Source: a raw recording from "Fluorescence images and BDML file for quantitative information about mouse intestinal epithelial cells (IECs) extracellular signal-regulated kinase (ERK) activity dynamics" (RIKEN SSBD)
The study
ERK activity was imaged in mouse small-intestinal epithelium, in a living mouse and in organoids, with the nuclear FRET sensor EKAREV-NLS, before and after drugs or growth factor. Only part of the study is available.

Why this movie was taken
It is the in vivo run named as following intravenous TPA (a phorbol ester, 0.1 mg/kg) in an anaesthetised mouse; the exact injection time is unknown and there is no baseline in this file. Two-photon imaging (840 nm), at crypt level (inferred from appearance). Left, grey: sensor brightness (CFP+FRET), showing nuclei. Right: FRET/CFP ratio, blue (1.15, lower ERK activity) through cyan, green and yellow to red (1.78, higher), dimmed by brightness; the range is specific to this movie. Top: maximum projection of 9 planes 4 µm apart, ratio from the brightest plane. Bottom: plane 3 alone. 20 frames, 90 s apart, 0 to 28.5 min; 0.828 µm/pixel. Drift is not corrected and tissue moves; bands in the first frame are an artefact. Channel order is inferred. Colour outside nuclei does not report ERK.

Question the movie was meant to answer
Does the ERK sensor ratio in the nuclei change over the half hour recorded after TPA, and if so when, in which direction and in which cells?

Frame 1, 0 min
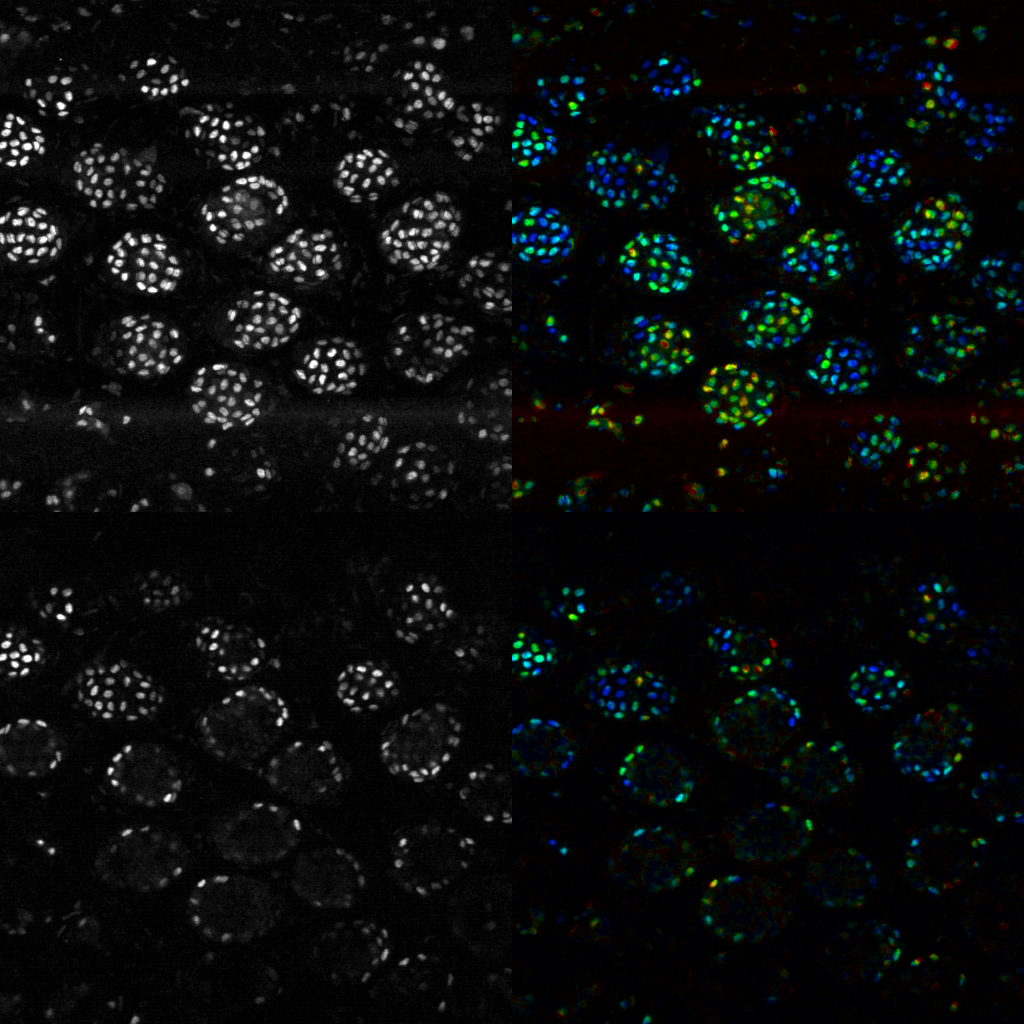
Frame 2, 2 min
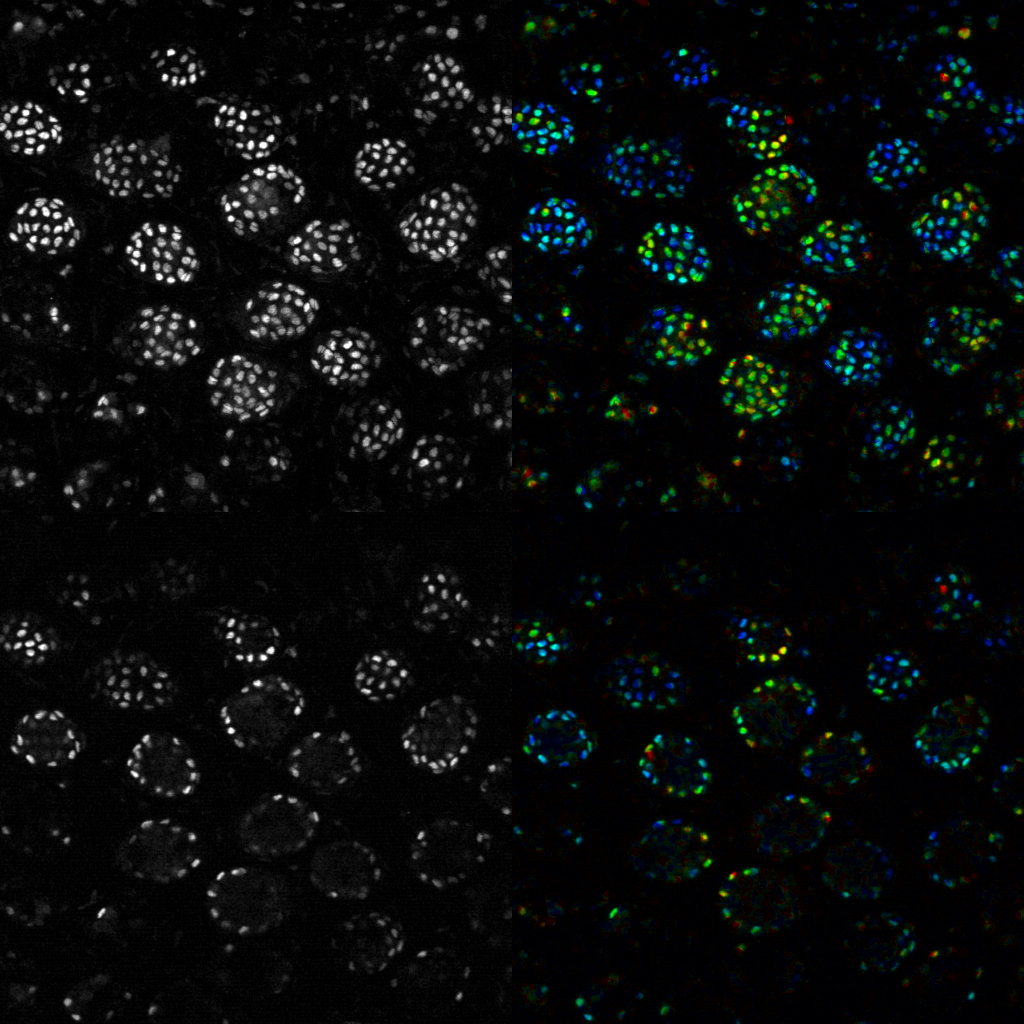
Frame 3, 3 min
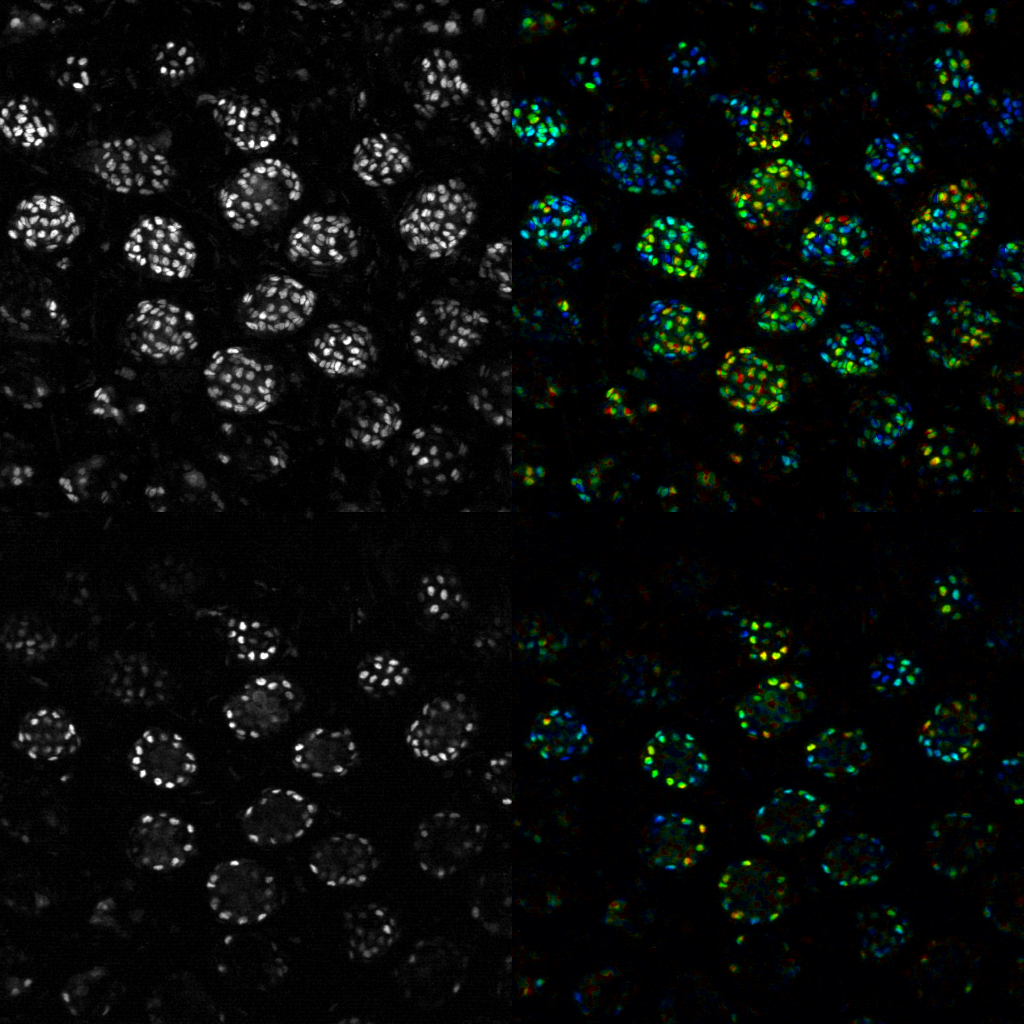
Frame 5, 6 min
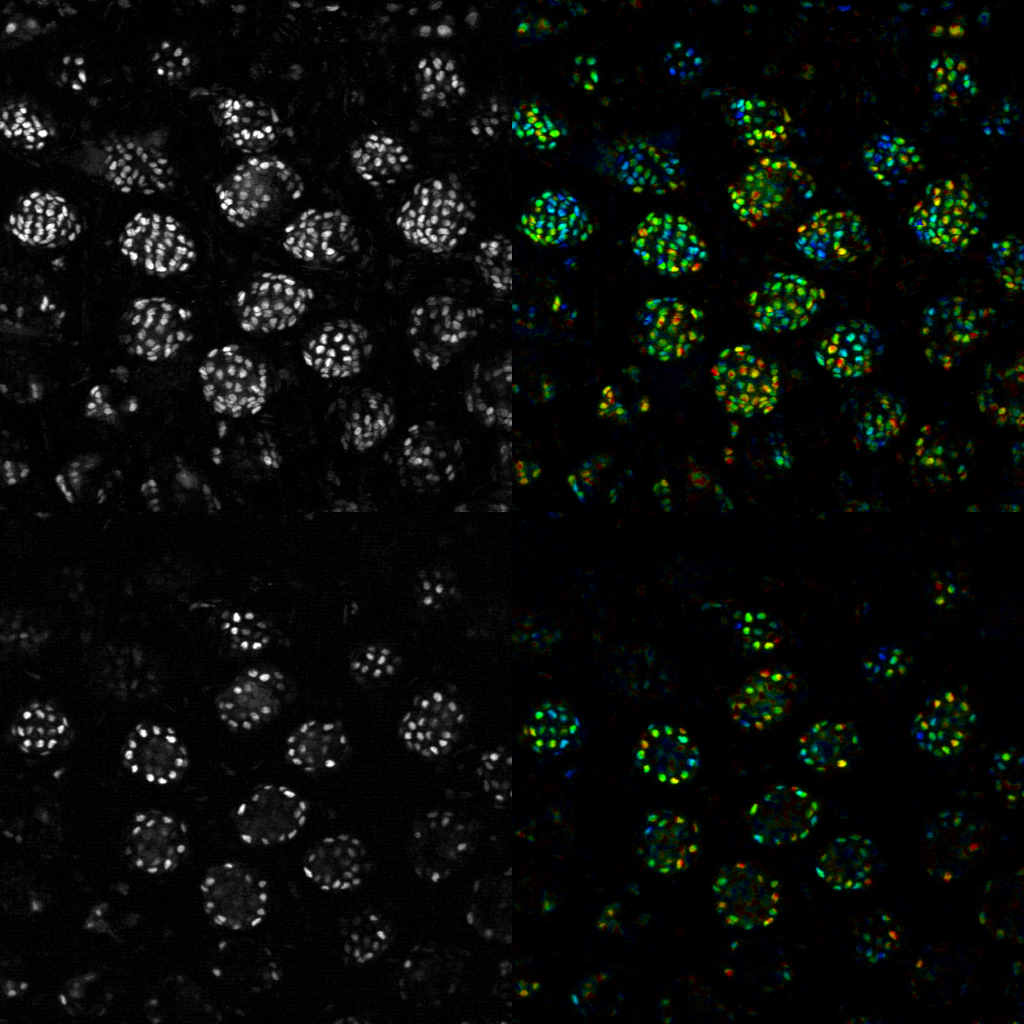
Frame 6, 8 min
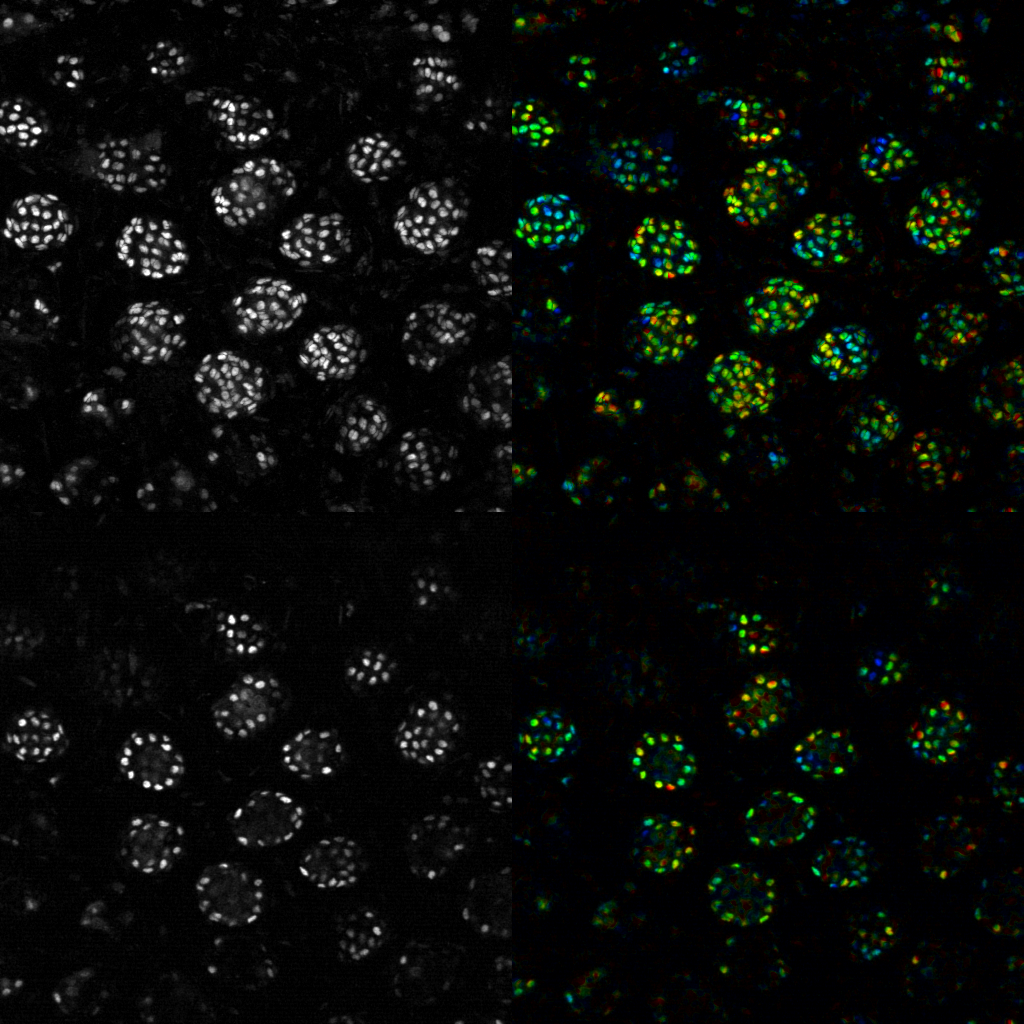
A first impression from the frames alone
A clustered group of cells stays at low ERK activity while neighbours in the same crypt respond. Seen: several nuclei in this small crypt stay near the bottom of the range through the movie, also in plane 3, while others beside them rise to intermediate. They are bright, so dimness does not readily explain the low reading, and they are still very low at 24 to 28 min. Inference: these cells may lack an effective PKC-to-ERK link, have strong phosphatase activity, or belong to a different type, for example Paneth or another secretory lineage. The ratio display bottoms out at 1.15, so a small rise below that could be hidden.

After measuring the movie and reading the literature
Two neighbouring gut cells stay low after TPA
After a drug that raises the ERK sensor signal across a mouse's intestinal crypts, two bright neighbouring nuclei stayed near the bottom of the scale for half an hour while 13 of 16 followed nuclei in their crypt rose clearly, although the display's lower limit hides how much those two really changed.

What the claim most needs is missing: raw channel values, a baseline before TPA, a second movie and any lineage or phospho-ERK stain. So whether these cells fail to respond, and why, is untested.

What is seen is narrower than the first reader wrote. Across the field the median ratio climbs from 1.32 to about 1.49 within roughly 8 min and then holds. In the crypt in question, 13 of 16 followed nuclei rise by 0.11-0.27, and three rise by 0.025 or less. Two of those three are bright neighbours about 9 px apart; the third is dim, on the opposite side, with 12 usable frames. Several nuclei of the initial blue patch do rise, so there is no broad non-responding side.

The pair's late medians are 1.177 and 1.166, with single-frame excursions up to 1.27. They were matched in 18 and 19 of 20 frames. Over the field, 4 of 251 nuclei start and stay below 1.22, out of 58 that start there; the other two are single, dimmer and in other crypts. Adjacency of low nuclei is not robust: p ranges from 0.026 to 0.18 with the cut chosen, and was 0.11 within crypts. The 0.002 figure for bright nuclei was calculated after seeing them.

Could the display have made it? Maximum projection did not create the lower nucleus's reading, because its pixels come from plane 3 in nearly all frames; for the same reason plane 3 is not an independent confirmation. The upper nucleus has only 8 usable plane-3 frames, one of them reading 1.26. The colour floor could well hide a response. Floored pixels fall from 48% to 23% and 100% to 36%, so both probably rise somewhat. Estimation below the floor suggests about 0.03 for the upper nucleus; the lower cannot be bounded and a full rise is allowed. Brightness does not explain low values in general, but 16% and 5% of core pixels are saturated on the display and raw saturation cannot be checked. An abnormal sensor also remains possible.

The likely source paper, PMC5988836, reports the average TPA rise and plots 50 cells (Fig. 1d, not viewable); the passages read do not discuss persistently low cells. The nearest known result opened is PMC6606648: ERK competence differs by cell type in intestinal organoids, with DUSPs as candidates; Paneth cells there respond to KRAS, which weakens the Paneth suggestion. 

Left as new is an anecdote of two low neighbours in a living crypt: low level real on display, response size unresolved, mechanism untested.

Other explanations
1. Full-sized rise hidden under the 1.15 display floor: about 25% for the pair as a whole. For: floored pixels fall; lower nucleus cannot be bounded. Against: upper nucleus's estimated rise is about 0.03; 54 of 58 nuclei starting below 1.22 came out above it.
2. Abnormal or partly silenced sensor giving a fixed low ratio: about 17%. For: bright, near fixed, only 4 of 251. Against: short excursions to 1.20-1.27. Raw channels needed. CFP/YFP recombination is known for virally delivered sensors (PMC4542544, abstract only); relevance to this mouse untested.
3. Detector saturation or overlying blue signal: about 9%. For: 16% and 5% of core pixels saturated on the display; dim signal around the pair is blue (1.18-1.19). Against: other equally bright nuclei are not low; surround about 0.02 linear, the field median; surround ratio tracks the nucleus everywhere (rho 0.87), as blur would.
4. Cell replacement, motion or depth exchange: about 4%. Against: 18-19 of 20 frames matched, separation 6-11 px. For: frames 9, 14 and 17 are partly unmatched, and in-plane motion is large.

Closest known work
Nearest opened: PMC6606648 (Brandt et al. 2019, passages): in mouse intestinal organoids KRAS-G12V activates ERK only in some cell types, bulk enterocytes do not respond, with DUSP1/5/6 as candidates. Same: cell-dependent ERK competence in this epithelium. Differs: oncogene over a day, slow FIRE reporter, not TPA in vivo; its Paneth cells were responsive, against the reader's Paneth idea. Left as new: only the anecdote of 2 adjacent low nuclei after acute TPA in a living mouse.
PMC5988836 (opened, passages): same experiment, average rise and per-cell swarm; no persistently low cells described in the passages read.
PMC8807877 (opened, passages): phospho-ERK and secretory fate; goblet differentiation depends on active Mapk; no acute stimulus.
PMC4337632 (opened, passages): topical TPA in sensor-mouse skin, slow average rise; no persistently low cells in passages read.
PMC6387119 (opened, passages): review; ERK activity differs among cell types, sensor silenced in intestine with age.
PMC4542544 (abstract only): CFP/YFP recombination in viral FRET sensors.
PMC8321669 (opened, passages): nothing relevant found on Paneth ERK.

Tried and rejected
- First hue conversion showed zero floored pixels; true floor is hue 231, so values were recalibrated.
- Brightness bias: not supported, weak positive correlation.
- Overlying blue signal: ordinary in size, though blue around the pair.
- Clustering over the field: p=0.026 to 0.18 depending on the cut, 0.11 within crypts (crypt grouping imperfect, 50 nuclei unassigned). Not a robust result.
- Flicker of the pair: r=0.46 over 13 frames, uninformative.
- Plane 3 as an independent check: rejected for the lower nucleus, since the projection uses plane 3 there (88-100% of pixels in frames 2-20); a check.
- Literature searches: no direct match.

